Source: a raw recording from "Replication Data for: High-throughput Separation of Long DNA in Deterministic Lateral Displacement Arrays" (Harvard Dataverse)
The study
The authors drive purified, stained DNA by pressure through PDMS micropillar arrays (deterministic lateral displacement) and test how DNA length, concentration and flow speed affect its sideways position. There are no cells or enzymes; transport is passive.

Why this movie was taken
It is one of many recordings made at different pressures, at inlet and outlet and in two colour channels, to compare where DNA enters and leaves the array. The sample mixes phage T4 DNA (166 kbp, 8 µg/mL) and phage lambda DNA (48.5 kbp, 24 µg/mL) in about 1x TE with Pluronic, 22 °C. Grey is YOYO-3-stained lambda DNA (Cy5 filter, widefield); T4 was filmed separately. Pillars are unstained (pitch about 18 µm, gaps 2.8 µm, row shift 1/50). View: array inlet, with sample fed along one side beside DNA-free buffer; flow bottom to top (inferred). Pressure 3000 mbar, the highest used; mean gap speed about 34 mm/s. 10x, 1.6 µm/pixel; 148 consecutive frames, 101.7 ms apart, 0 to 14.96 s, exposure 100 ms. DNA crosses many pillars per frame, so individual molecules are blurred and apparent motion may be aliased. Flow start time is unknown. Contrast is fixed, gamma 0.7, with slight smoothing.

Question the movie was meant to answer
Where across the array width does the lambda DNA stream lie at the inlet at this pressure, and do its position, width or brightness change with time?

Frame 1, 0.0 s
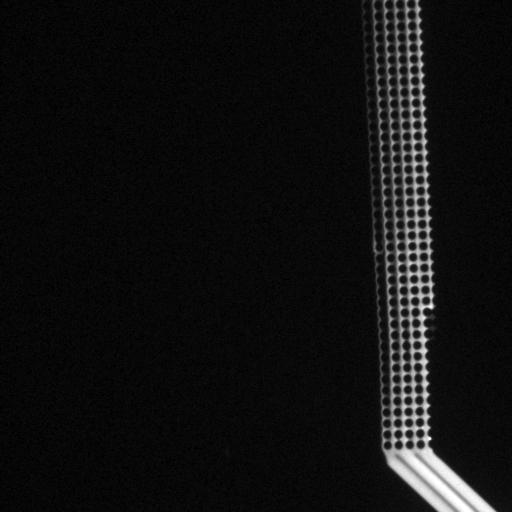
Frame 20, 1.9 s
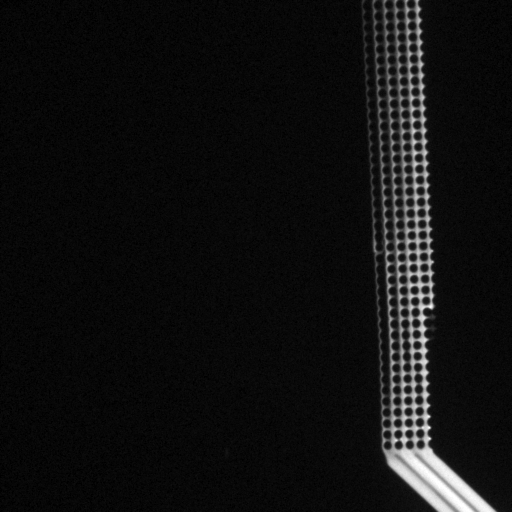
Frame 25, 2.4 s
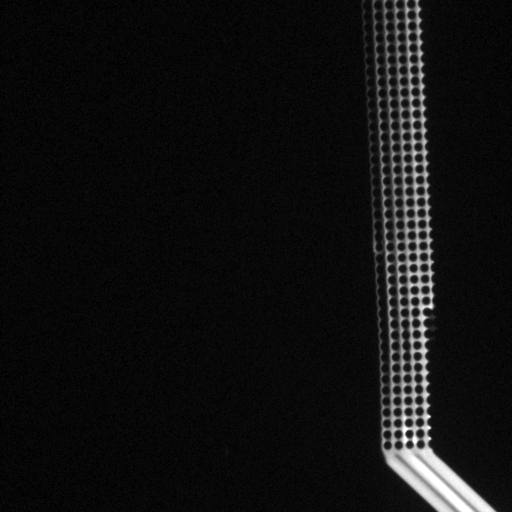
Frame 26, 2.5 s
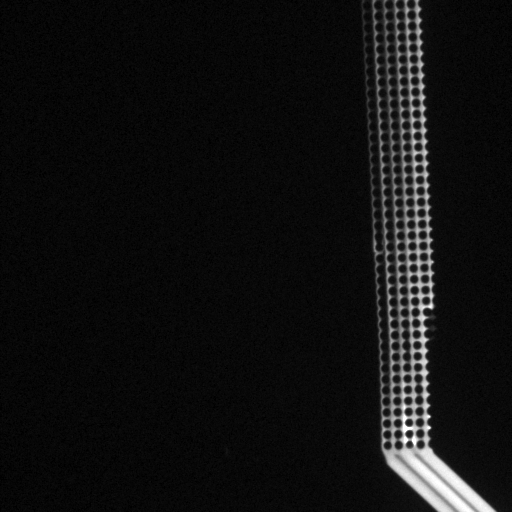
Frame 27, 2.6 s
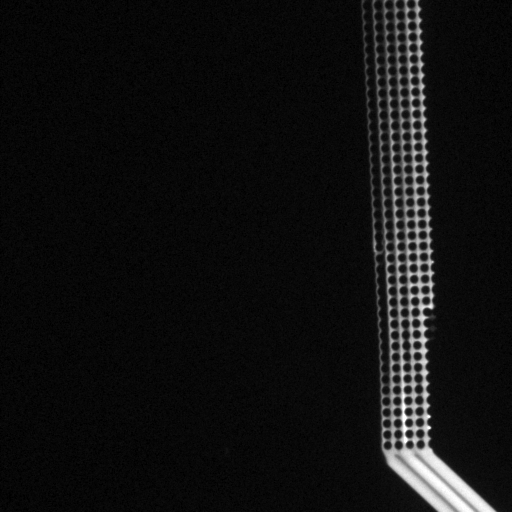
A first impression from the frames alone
Outer entrance sites load slowly with lambda DNA and discharge abruptly, like a relaxation cycle. Each of three fixed sites gains DNA over roughly a second or more and loses it within one or two 100 ms exposures, 6 to 11 times in 15 s by the notes' count. Neighbours often discharge separately (10.5 to 11.1 s, 14.4 and 14.8 s) but sometimes together (about 1.3, 8.6 and 13.2 s). Bleaching, passing parcels and progressive clogging do not give a slow ramp, a sudden drop and then recovery. The notes report no such cycle at these sites at 100 and 200 mbar, so fast flow seems to be needed. Candidates are DNA collecting in a slow wall pocket until drag strips it, DNA hooking on pillars and pulling free, or a polymer-driven vortex that grows and sheds. Unstable flow of this kind is known for more concentrated lambda in pillar arrays [PMC10603618]. A reversible cycle at about 32 µg/mL total DNA would be of interest for DLD sorting because it stores and releases sample near the wall.

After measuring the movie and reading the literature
Wall pockets fill with DNA, then suddenly empty
In one recording at the fastest flow, three tiny pockets along the side wall of a DNA-sorting chip slowly filled with DNA and lost it within about a tenth or two of a second, 26 times in 15 seconds, and neighbouring pockets emptied together more often than chance.

What cannot be tested here comes first. There is one recording at 3000 mbar, no bead or dye control, no intermediate pressure and no view of the flow itself. The mechanism is inference.

What is seen: three cusps on the outer wall at the array entrance fill with lambda DNA over roughly 0.5 to 3.6 s and lose it within one or two 100 ms frames. This happened 26 times in 15 s (6, 8 and 12 drops), each time to nearly the same floor. The movie is consecutive raw frames with light smoothing and fixed contrast, so projection, averaging or excerpting did not create it. Clipping and gamma distort the tops, but pixels that never clip show the same sawtooth. Drift, brightness and supply do not explain it. The observation is confirmed.

The 'relaxation cycle' reading is only partly supported. Intervals are irregular and release levels vary by 13-18%, so a fixed threshold is not supported. Neighbouring pockets do empty together more than chance (10 coincidences, 2.9 expected, p=0.0007). Upstream-first order appears in four of six shared episodes, with one tie and one reversal (p=0.19), so a downstream cascade is unproven. All three bright clumps were followed by a release, but 21 of 26 releases have no such clump, and with all six feed outliers p=0.07.

Four slower movies show no cycle. The lambda ones also lack the ramp expected if filling merely scaled with flow, and their pockets hold about a third as much relative to the lane. Against this, small cycles would have been missed, T4 pockets at low pressure sometimes reach intermediate fullness, and the 3x3-pixel pocket mean here never exceeds the lane or feed. Concentration above the stream is thus not shown.

I favour polymer-driven retention and shedding (60%), over sticking and tearing (25%). No vortex is resolved and released DNA was not detected downstream.

The source paper mentions stream instabilities at 3 bar, and its Video S1, not available, may show this. The nearest paper opened, PMC10893274, describes periodic accumulation and shedding of DNA at pillars at 400 ug/mL. The kind is known. What remains new is the place, sidewall cusps of a DLD sorter, and the dilution, about 32 ug/mL with each DNA below its own overlap concentration. Practically, a sorter may store sample at its wall and release it in bursts.

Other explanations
1. Sticking or hooking of strands or clumps in the cusps, torn off by drag, without elastic instability (25%). For: fixed local sites, clumps in the sample, little Pluronic, debris stuck elsewhere at low pressure. Against: similar behaviour at several cusps, repeatable floor, synchrony.
2. Slow exchange filling a DNA-poor pocket with ordinary stream, emptied by flow disturbances (7%). For: 3x3 means never exceed the lane or feed. Against: low-speed pockets stay poor, with no ramp.
3. Passing clumps as sole cause (4%). For: 3 of 3 parcels followed by a drop. Against: 21 of 26 drops have no such parcel.
4. Supply or pressure pulsation from the manifold (3%). It could contribute to synchrony. Against: steady feed and lane, many single-site drops.
5. Imaging artefact (1%). Against: drift, brightness, duplicate-frame and clipping checks.
Separately, whether fast flow is required is open: absence in 4 slower movies and no expected ramp support it, but only large cycles would be detected (injected sawtooth recovered at about 6-12 local SDs; about 2-6 units in lambda, 7-23 in T4), so smaller cycles are not excluded.

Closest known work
Nearest, opened: PMC10893274 (same group, 2024). Same: 'periodic cycles of accumulation and shedding of DNA mass' in vortices in pillar gaps; blob shedding that cascades downstream in a column; cites Kawale et al. for 'dead zone washing'. Differs: 400 ug/mL lambda (C/C* about 4), other arrays, pillar vortices rather than sidewall cusps. Left as new: the same kind of fill-and-empty behaviour in sidewall cusps of a DLD array at 32 ug/mL total DNA (C/C* 0.62 lambda + 0.53 T4).
PMC10603618, opened: DNA-filled vortices between triangular pillars vanish before waves, likened to dead-zone buildup and washing; 400 ug/mL.
PMC9611613, opened: source, stream instabilities only.
PMC4643225, PMC5018825, PMC4538384: search abstracts only; not the same. Kawale's papers were not read.

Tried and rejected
Fixed-threshold release: not supported. Refill time constants: unreliable because of clipping. Enrichment above feed: not demonstrated. Downstream cascade: 4 upstream-first, 1 tied, 1 reversed episode, p=0.19. Clump trigger: p=0.03 on 3 parcels chosen after viewing, p=0.07 with all 6 feed outliers. Released DNA in the lane: not detected. The skewness map found the wall cusps and the frame 25-27 clump track in the main movie and no comparable wall sites in 4 others.

